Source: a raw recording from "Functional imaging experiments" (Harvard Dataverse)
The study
The authors image one mushroom body output neuron type (MBON03, MBON04 or MBON22) by two-photon microscopy in head-fixed flies on an air-supported ball. Each of 27 flies has five 5-min trials: alone, before, during, 1 h after and 2 h after a second fly enters the arena. Some flies are single-housed, some group-housed; some never meet a second fly.

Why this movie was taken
It is the 1 h trial, both flies still together, of an adult female inferred from its file label to be group-housed; her alone trial is the control. MBON03 (MBON-beta'2mp) neurites express both reporters. Three panels show one field: top, green, GCaMP6s (calcium); middle, GCaMP6s dF/F, black (0 or less) to pale yellow (3.5 or more), F0 being each pixel's 20th percentile; bottom, magenta, calcium-insensitive tdTomato. Single plane, 0.311 µm/pixel, orientation unknown; 300 frames 1.00 s apart, each a mean of 8, aligned and smoothed. No timed stimulus; walking and encounters are not shown. Drift, deformation and bleaching are uncorrected, so changes shared with tdTomato may not be calcium. The authors excluded the first minute because scan onset appeared to affect fluorescence.

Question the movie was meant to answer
Does calcium in MBON03 neurites change during this trial, and if so when, where, and independently of tdTomato?

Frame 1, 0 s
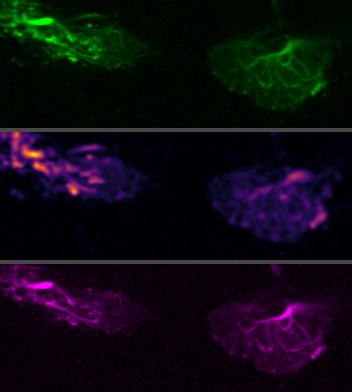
MBON03 is a mushroom body output neuron with one cell per hemisphere. From other work, its dendrites fill the β'2mp compartment of one lobe, and its main axon ends beside that lobe in the crepine and superior medial protocerebrum, with a smaller axon crossing to the other side (PMC4273437). The dendrites pool odour- and state-responsive Kenyon cell input, local dopaminergic neurons tune those synapses, and glutamatergic boutons carry the result onward; odours raise calcium in dendrites and boutons alike (PMC4416108). GCaMP6s clears over a second or more, so these one-second means report sustained activity or bursts rather than single spikes. The experiment asks whether this output fluctuates an hour into company with another fly.

A compact arbor, with a thick process splitting into fine branches, is probably dendrite within one lobe. The other group lies across a gap of about 17 µm. Its bouton-like beads are probably axon terminals, and the fine neurites beyond them are probably the dendrite of the partner cell in the opposite lobe: in this fly's alone trial a branching trunk runs into them. One plane cannot prove this.

The neurites start above their low-end baseline, with dF/F highest in the beads and in one thick process. The beads and the fine neurites next to them both carry about 1.5 times more GCaMP6s per tdTomato than the arbor, so this may be a difference between sides or reporter levels rather than resting calcium in boutons. This frame falls in the excluded first minute, so scan onset, later bleaching or drift could also produce the elevation.

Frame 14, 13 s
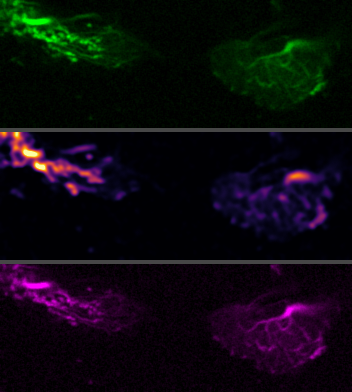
MBON03 shows a brief calcium-like rise and then a decline that probably belongs to scan onset. The GCaMP6s-to-tdTomato ratio climbs within the first second in the arbor, the fine neurites and the beads, and by 10 s it has fallen about 17% in the arbor and fine neurites and 12% in the beads, while tdTomato dims only a few per cent in the arbor. Falling β' Kenyon cell drive could produce this, but the same fly's alone trial starts with the same one-second rise and a very similar decay, so the onset of laser scanning is the better explanation. That may be a real neuronal response to the light or a change in the indicator.

The later jump is different. Between 11 and 13 s the beaded neurites and the thick process entering the arbor rise sharply in dF/F, which alone would resemble a burst of output. Yet tdTomato brightens and gains a beaded pattern in the same neurites, the arbor's branches and fork are redrawn in both reporters, and the beads' ratio gains only about 4%. The brain has therefore probably shifted, perhaps as the fly moved, bringing other neurite segments into the plane, and little of this step is calcium.

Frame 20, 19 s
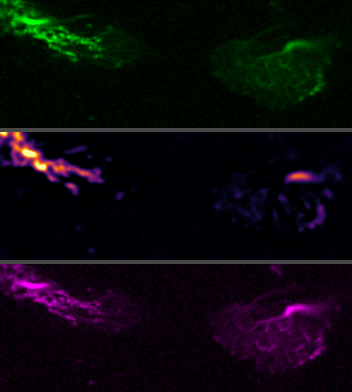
MBON03's branched arbor probably loses calcium steadily here, by about a fifth. Its GCaMP6s-to-tdTomato ratio falls from 14 to 19 s, and most of the fall comes between 14 and 17 s, while tdTomato structure barely changes. The fine neurites beyond the beads lose a similar share and the beads only about 4%. Movement therefore does not explain the decline. A drop in synaptic drive, with calcium being pumped out, would fit, but the alone trial of the same fly declines over the same seconds, so this is probably the tail of the scan-onset effect, still within the excluded first minute.

The beaded neurites' larger swing is movement. They lose dF/F until about 15 to 16 s and regain it by 18 to 19 s, and tdTomato reshapes as they do: the arbor's fork and loop sharpen at 14 to 16 s, then shrink to a hook with finer branches, while the beads become more distinct. Relative to tdTomato the beads do not rise again. The brain has probably moved back and forth through the plane, which supports the same reading of the 13 s jump and argues against two bursts of output.

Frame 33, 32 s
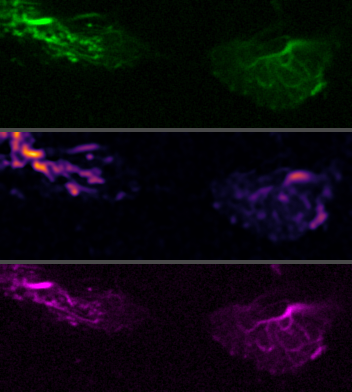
MBON03 finishes its early decline and then takes up calcium quickly. The arbor's GCaMP6s-to-tdTomato ratio keeps sinking to a low at 28 to 29 s, then climbs by over 40% by 32 s, beginning between 29 and 30 s. tdTomato keeps much the same fork, loop and branches from 29 s on, so position explains little of it. The fine neurites beyond the beads rise by about a third and the beads by about 15%, so both sides share it. A common increase in Kenyon cell drive, depolarising the neurons and opening calcium channels, would fit, though the input is not visible. The excluded minute matters here: the same fly's alone trial also dips and then peaks near 32 s, so a delayed response to scan onset is at least as likely as anything to do with company.

The larger dF/F swings in the beaded neurites, down by 23 s, up by 28 s and down again by 30 s, follow tissue movement: at 28 s tdTomato returns to its 19 s pattern, then the fork and loop reappear. The beads' ratio is at its lowest at 28 s, so that dF/F peak is not an output burst.

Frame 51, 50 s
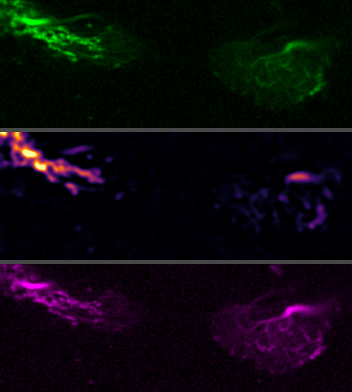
MBON03's branched arbor probably holds raised calcium for several seconds and then loses it. The GCaMP6s-to-tdTomato ratio peaks at about 35 s, stays up until 38 s, remains partly raised at 40 to 41 s and falls to a low by 47 s, roughly a quarter below its peak, while tdTomato keeps nearly the same fork, loop and branches. That mismatch fits a transient increase in synaptic drive, followed by channel closure and calcium extrusion. The fine neurites beyond the beads slip back from about 33 s and the beads change little, so this rise is mainly in the arbor, perhaps because the two sides belong to different cells. This is still the excluded minute, so a scan-onset effect remains possible.

The beaded neurites' dF/F alternates, higher at 35 and 41 s and lower at 38 and 44 s, as the tdTomato-filled thick process beside them changes shape; relative to tdTomato they barely vary. Their surge at 50 s comes with sharper tdTomato beads and loss of the arbor's loop, so tissue movement explains most of it. But their ratio, and that of the fine neurites, also climbs by about a tenth or more from 47 to 50 s while the arbor stays low, so a small calcium rise on that side is likely.

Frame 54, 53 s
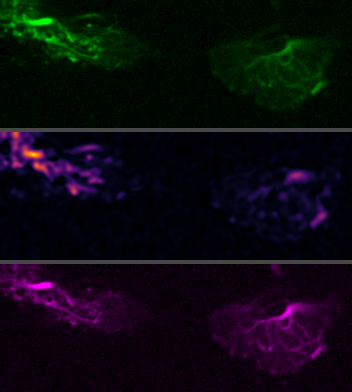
MBON03's beaded neurites lose dF/F steadily from 50 to 53 s, at a pace that would fit calcium being pumped out after a burst, but their calcium probably changes little. tdTomato loses its crisp beads over the same seconds, smoother strands take their place, and the arbor's loop returns by 51 to 52 s. Relative to tdTomato the beads and the fine neurites stay level, about a tenth or more above where they stood at 47 s in a matching tissue position. Tissue moving back through the plane therefore explains the fall, while the small rise that began before 50 s outlasts the movement. Sustained drive to that side would fit better than a single burst.

The branched arbor gains a little between 52 and 53 s: its GCaMP6s-to-tdTomato ratio rises about 8%, while tdTomato keeps the fork and loop it already had. The haze that appears in the fine neurites is matched by returning tdTomato and is not a separate rise. The arbor's step could mean stronger synaptic drive opening calcium channels, but it is a single small change within the excluded minute, so it needs to persist before it counts as a calcium rise.

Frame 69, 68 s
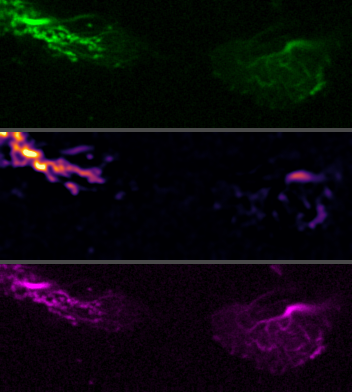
MBON03 probably holds a small calcium rise for several seconds and then loses it, so the small arbor step at 53 s did persist. The branched arbor's GCaMP6s-to-tdTomato ratio is highest at 56 to 58 s, only about 5% above 53 to 55 s, then slips and is some 10% lower by 65 to 66 s, while tdTomato keeps much the same fork, loop and branches. The fine neurites beyond the beads and the beads themselves rise with it between 54 and 56 s, by about a tenth, and stay up to about 60 s. A rise shared by both sides fits a brief increase in common synaptic drive followed by calcium clearance. It begins within the excluded minute but fades beyond it.

The beaded neurites' dF/F brightens at 56 s and again from 66 to 68 s, when tdTomato also becomes more beaded. The first surge is therefore partly calcium. By 68 s the arbor is redrawn in both reporters, so movement explains much of the second; the beads' ratio is only slightly up from 64 s, while the arbor's is at its lowest for this interval.

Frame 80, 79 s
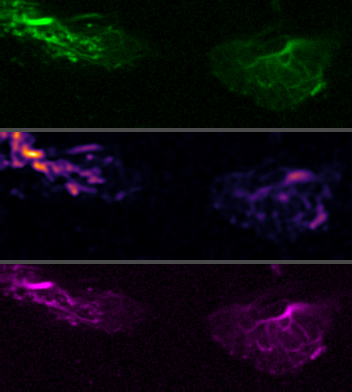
MBON03 probably has two calcium rises here, both outside the excluded first minute. The first is brief: the branched arbor's GCaMP6s-to-tdTomato ratio rises about 12% by 70 s and is gone by 72 s, while tdTomato keeps almost the same fork, loop and branches from 69 s on. The fine neurites and beads hardly follow it. The second starts between 74 and 75 s and is strongest at 79 s, about 30% above its starting level in the arbor. The fine neurites beyond the beads gain about 15% by then and the beads about 8%, without a matching tdTomato change. That shared timing strengthens the case for a common increase in synaptic drive to MBON03 dendrites on both sides, with channels opening and calcium entering, though the input is unseen.

In dF/F the beaded neurites seem to follow a different course, dropping by 70 s, recovering at 74 to 75 s and dipping at 77 s, but tdTomato beads soften and sharpen with those swings. Once tdTomato is taken into account, the beads climb slowly with the arbor from 74 to 79 s, so a small calcium gain in the terminals is probable.

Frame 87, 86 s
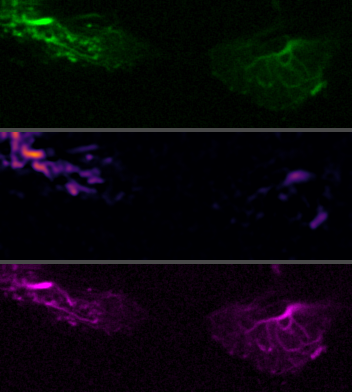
MBON03 probably lets the calcium rise that peaked at 79 s run down. The branched arbor's GCaMP6s-to-tdTomato ratio eases by 80 to 81 s, lingers through 82 to 83 s, then falls faster and by 86 s is about a quarter below its peak. tdTomato keeps its fork, loop and fine branches without a comparable loss, so neither lost focus nor shared bleaching easily explains the fall. GCaMP6s usually clears over a second or more, so this drawn-out decline probably reflects synaptic drive tapering off, rather than one burst simply being pumped out; the earlier rise at 70 s vanished within about 2 s. The thick process and a short segment at the arbor's edge dim too but stay above baseline, perhaps because of a position offset.

The fine neurites beyond the beads also lose their faint haze, by about a tenth. The beaded neurites' dF/F dips at 81 s, recovers at 82 s and falls by 86 s. Their ratio to tdTomato falls only about 6 to 9% over the interval, in nearly the same tissue position, so the terminals probably lose a little calcium too, much less than the arbor.

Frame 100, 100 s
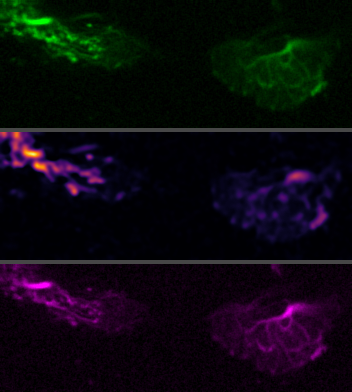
MBON03 probably takes up calcium twice, on both sides. A first rise peaks at 88 s: the GCaMP6s-to-tdTomato ratio climbs about 18% in the branched arbor and 15% in the beads within two seconds, with the fine neurites joining, then sinks by 92 s. tdTomato keeps much the same branches at 86 and 88 s, so this bead rise is not just position. The second begins at 99 s and fills nearly the whole arbor at 100 s, when its ratio is about 23% above 98 s, with no matching tdTomato gain. The fine neurites beyond the beads rise by a similar share and the beads by about 14%. That repeats the shared pattern of 79 s and fits renewed synaptic drive opening calcium channels in dendrites and terminals together. Its onset takes about two seconds, but its duration is still unknown.

Between the two, the arbor stays low and patchy. The beads' dF/F peak at 96 s is mostly movement, since tdTomato beads sharpen, the arbor's loop is less distinct, and the beads' ratio hardly changes.

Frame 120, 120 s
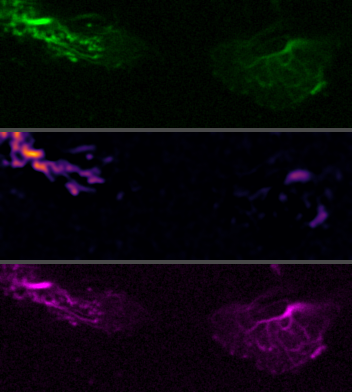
MBON03 probably holds its clearest calcium rise so far for about twelve seconds on both sides of the brain, then lets it run down. The branched arbor's GCaMP6s-to-tdTomato ratio peaks at 101 s, stays 25 to 30% above its usual level until 112 s, falls through 113 to 115 s and is at baseline or below from 116 to 120 s. The fine neurites beyond the beads share the plateau, rising 15 to 25%, and so do the beads, rising 10 to 18%; all three fall together from 112 to 116 s. tdTomato shows no comparable loss. A plateau this long suggests sustained common synaptic drive, with calcium channels kept open in dendrites and terminals, rather than one burst being cleared. From other work, odours raise calcium in both parts of this cell type (PMC4416108), so a shared rise is expected when drive reaches the axon.

The beaded neurites' extra dF/F surge at 110 s is probably mostly movement, since tdTomato beads sharpen and the arbor is redrawn, then both revert by 113 s. It sits on top of the plateau: the beads' ratio is already high in a steady position at 103 to 108 s.

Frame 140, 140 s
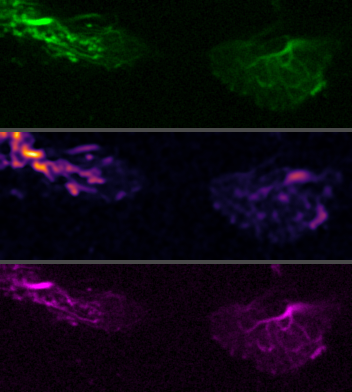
MBON03 probably stays near its low calcium level for most of this interval, then takes up calcium on both sides at once. A small first rise spreads through the branched arbor between 121 and 123 s and fades by 127 to 130 s. The fine neurites beyond the beads and the beads peak later, near 127 s, and stay slightly raised until about 132 s after the arbor has faded. That mismatch fits two partner cells receiving partly different input.

The arbor is mostly quiet until 138 s, then rises by about 30% in its GCaMP6s-to-tdTomato ratio over two seconds, filling with diffuse dF/F by 140 s. The fine neurites gain about as much and the beads about 13%, together with the thick process and the arbor-edge segment. tdTomato keeps its fork and loop and its beads do not sharpen, so movement does not explain it, and the rise remains after the slight lift in the faint GCaMP6s background is removed. Renewed common synaptic drive, depolarising MBON03 dendrites and terminals, is the likely cause, although the input is unseen.

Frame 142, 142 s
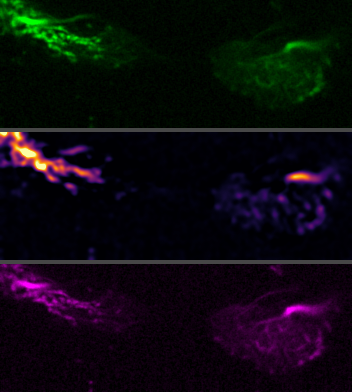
MBON03 probably keeps its raised calcium while the brain tissue shifts through the plane, so the apparent burst in the beaded neurites and thick process is mostly movement on top of a real rise. Their dF/F climbs steeply by 141 s, and the thick process brightens a little more by 142 s. Over the same two seconds tdTomato loses the arbor's fork and loop, brings the thick process into view as a smoother bend, and sharpens the bead strands. Small spots far from the neurites also appear in both reporters, as expected if new tissue enters focus. Relative to tdTomato the beads gain only about 4%.

The diffuse signal appears to run the other way: the fine neurites beyond the beads lose most of their haze, and the branched arbor becomes patchier. But tdTomato weakens in the fine neurites too, and their ratio slips only slightly by 142 s, as does the arbor's. Calcium therefore stays well above its level before 139 s on both sides, which supports the shared rise at 140 s. Continued synaptic drive would hold it there.

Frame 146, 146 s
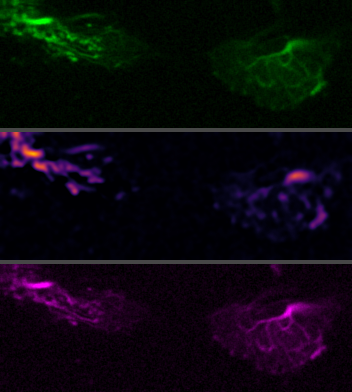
MBON03's beaded neurites and the fine neurites beyond them probably clear calcium here, while the branched arbor holds on to more of its own. The brain tissue also slides back through the plane, undoing the 141 s shift: tdTomato regains the arbor's fork and loop, its bead strands soften, and the distant spots fade. Movement therefore exaggerates the beads' loss of dF/F, which is small through 143 s and steeper from 144 to 146 s. It does not explain all of it. The GCaMP6s-to-tdTomato ratio falls by 15 to 17% in both the beads and the fine neurites from 143 to 146 s, and at 146 s the beads stand well below their 140 s level although tdTomato has returned to nearly the same pattern.

The arbor's ratio stays near its 140 s level until 145 s and then drops only about 7% at 146 s, with the same fork, loop and branches. Waning synaptic drive on one side before the other would fit, as would faster clearance in terminals and thin neurites; this plane cannot tell them apart.

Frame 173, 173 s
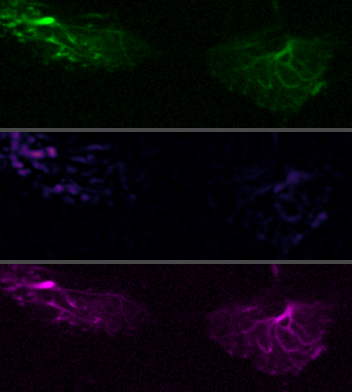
MBON03's branched arbor probably holds a second, smaller plateau of calcium before losing it and regaining some. Its GCaMP6s-to-tdTomato ratio dips at 147 s, stays 10 to 15% above its usual level from 149 to 155 s, falls by 157 to 160 s, and recovers between 164 and 169 s. tdTomato keeps nearly the same branches up to 164 s; the recovery overlaps a brief shift at 166 to 168 s but is still present at 169 s, when the branches return. This fits waning then renewed synaptic drive. The fine neurites beyond the beads barely join in. The beads gain about 6% at 155 s and stay slightly raised, much of their dF/F peak then coming from sharper tdTomato beads.

Between 169 and 173 s the brain tissue moves to a markedly different position, so the collapse of dF/F in the beaded neurites and thick process is not evidence that the neuron fell silent. tdTomato is redrawn too: the arbor now shows an open fork with long looping branches, while straighter strands replace much of the beaded network. Raw GCaMP6s remains bright in these new outlines. Because each pixel has its own baseline, much of the sustained dF/F in the beads and thick process until now was probably a position offset rather than high calcium.

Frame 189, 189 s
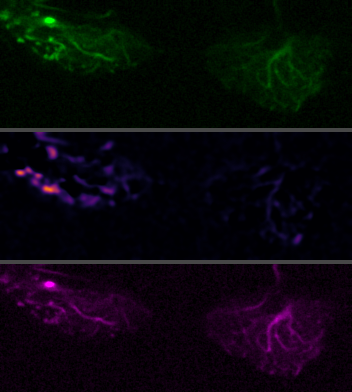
MBON03's brain tissue finishes its move within about a second of 173 s and then settles, so the jump in beaded-neurite dF/F by 176 s is not good evidence for calcium entry. tdTomato is redrawn with it: the thick process in the beaded group becomes a compact spot, a wavy strand replaces the straighter ones, and the arbor's fork becomes a hooked trunk. dF/F is patchy, bright where neurites now lie and black beside them, as expected when each pixel keeps a baseline from another position. The bead dip at 181 s, recovered by 184 s, comes with a slight change in the spot's shape and almost no change in the GCaMP6s-to-tdTomato ratio, so a smaller shift explains it.

The arbor gives the better calcium candidate. Its ratio rises about 15% from 184 s to a peak at 186 s, with diffuse dF/F spreading through the branches, and most of that is gone by 187 to 188 s, while tdTomato stays nearly the same. Brief synaptic drive followed by clearance would fit. The beads and fine neurites do not rise then. The fine neurites strengthen by about a tenth only at 189 s, when the arbor is level, so the two sides act separately here.

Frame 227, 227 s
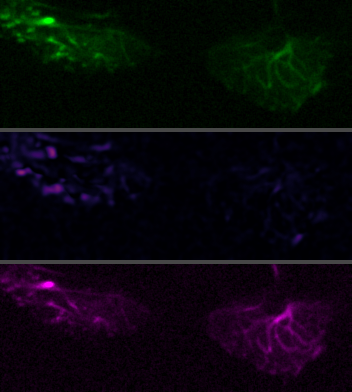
MBON03 probably has two calcium rises shared by both sides in this interval. The first peaks at 205 s and the second at 217 to 218 s; in each the branched arbor's GCaMP6s-to-tdTomato ratio is about 15 to 17% above its usual level, lasts about four seconds, and is joined by the fine neurites beyond the beads, more strongly the second time. The beads gain about 6 to 10%. At both peaks tdTomato shows nearly the same trunk, branches and wavy strand as in the quiet seconds around them. Brief increases in common synaptic drive, each followed by calcium clearance, would fit. A smaller rise from 190 to 193 s is strongest in the fine neurites and slight in the arbor, so the two sides are not always driven equally.

The brain tissue also moves back and forth between two positions, which explains much of the beaded neurites' remaining dF/F swings. At 195, 201 to 203, 208, 224 and 227 s the tdTomato spot gains a tapered tail and the long wavy strand breaks into shorter pieces, and dF/F in the beads dims; between these the compact spot returns. Those dips are therefore not good evidence of falling output.

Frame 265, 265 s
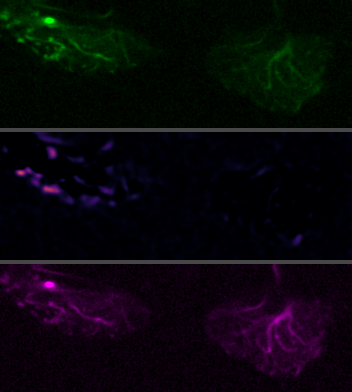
MBON03 probably takes up and loses calcium three times here, not always on both sides. At 231 s the fine neurites beyond the beads rise by almost a fifth and the beads by about 7%, while the branched arbor barely changes. All three then sink to a low at 247 to 248 s and rise together, the arbor peaking at 251 s, some 35% above that low; the tissue shifts during the trough but is settled at the peak. The arbor falls back by 254 s. At 258 s the fine neurites jump within about a second and the beads follow, holding to 261 s with little change in the arbor. Everything then declines to 265 s: the beads and fine neurites lose about 15 to 18% of their GCaMP6s-to-tdTomato ratio from 260 s, the arbor about a tenth. tdTomato keeps nearly the same fork, branches and wavy strand through this last decline, so calcium clearance after synaptic drive fits better than movement.

Rises that appear on one side only fit two partner cells with partly separate input. The beads follow the fine neurites beside them more closely than the arbor, as expected if they are mainly that side's own terminals. Their dF/F dip at 246 to 248 s also comes with a more tapered tdTomato spot, so it is partly positional.

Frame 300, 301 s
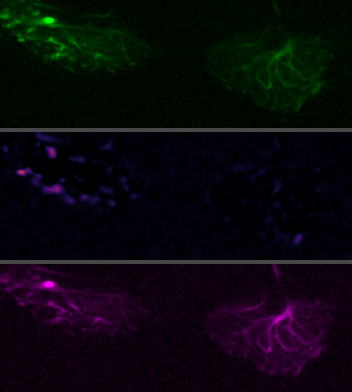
MBON03 probably has one clear calcium rise near the end, shared by both sides. The branched arbor's GCaMP6s-to-tdTomato ratio is low from 274 to 281 s, recovers slightly by 285 s, dips again, then climbs within two seconds to a peak at 291 s, about 13% above its 285 s value in a similar tissue position. The fine neurites beyond the beads and the beads follow, peaking at 293 s, roughly 14% and 8% above 285 s, and all three have faded by 297 to 298 s. Brief synaptic drive followed by clearance would fit. Part of the apparent onset comes from the tissue returning to its settled position at 289 to 291 s, and the lift in the faint GCaMP6s background comes only at 300 to 301 s, after the rise. A small bead and fine-neurite rise at 273 s coincides with a shift and is weaker evidence.

The beaded neurites' dF/F otherwise follows tissue position, redistributed at 271 and 287 to 289 s when the tdTomato spot gains its tapered tail.

Over the trial, the rises at 100 to 112 s and 139 to 145 s are the best evidence for changing calcium. Fluctuations of similar size occur in this fly's alone trial, and without encounter records none can be tied to the other fly.

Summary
MBON03 pools Kenyon cell input, tuned by dopamine, and carries it out of the mushroom body; this is known from other work, as is one cell per hemisphere (PMC4273437). The branched arbor is probably one cell's dendrite. Across the midline, the fine neurites are probably the partner's dendrite and the beads axon terminals.

In the excluded first minute the GCaMP6s-to-tdTomato ratio jumps within a second, decays to about 29 s and rises again at 31 to 38 s. The decay recurs in this fly's other trials and a peak near 32 s also appears in her alone trial, so scan onset probably causes much of it.

Afterwards the arbor rises briefly at 70 s, and at 79, 88, 100 to 112, 139 to 145, 149 to 155, 205, 217 and 251 s, and near 291 s. The fine neurites and, by roughly a third to a half as much, the beads share most of the larger rises. The brain tissue moves repeatedly, markedly between 169 and 174 s, and produces most of the beads' large dF/F swings.

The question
Yes, calcium probably changes, in all three groups of neurites and independently of tdTomato. The strongest evidence is at 100 to 112 s, when the arbor stays 25 to 30%, the fine neurites 15 to 25% and the beads 10 to 18% above their usual ratio in a nearly steady tissue position, and at 139 to 145 s. After the first minute the beads and the arbor rise and fall together (correlation about 0.7 before the large shift and 0.6 after), tissue position explains little of either ratio, and the link remains when the beads are compared with their immediate surroundings. Raw dF/F hides this: its largest bead changes (50, 110, 141 and 173 s) are mainly movement. The 173 s shift also changes what each pixel's baseline represents, so early and late dF/F cannot be compared directly. The arbor's ratio varies by about 10% after the first minute here and about 9% alone, so this trial gives no sign that company increases the fluctuations; one fly cannot settle it.

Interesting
First, the two sides usually change together with no lag at one-second resolution, yet sometimes one acts alone: the arbor at 70 and 186 s, the other side near 127, 231 and 258 s. Two partner cells could share a state signal and also receive separate input. I am moderately confident of the pattern, less so of which neurite belongs to which cell. Labelling single cells and imaging a volume would test it.

Second, rises last from about 2 s (70 s) to about 12 s (100 to 112 s). Brief input and sustained drive, perhaps linked to dopamine or behavioural state, could both act; several mushroom body dopamine neurons follow walking bouts (discussed in PMC10168698). I am confident that the durations differ, but not why. Imaging Kenyon cells or dopamine release with MBON03 while recording walking, and silencing each input, would separate them.

Third, the beads and the fine neurites beside them both carry more GCaMP6s per tdTomato than the arbor, in all five trials of this fly. A stable difference between sides, depth or reporter levels explains this better than resting calcium peculiar to boutons. Lifetime imaging of a calcium sensor, or a calcium-insensitive GFP beside tdTomato, would tell.

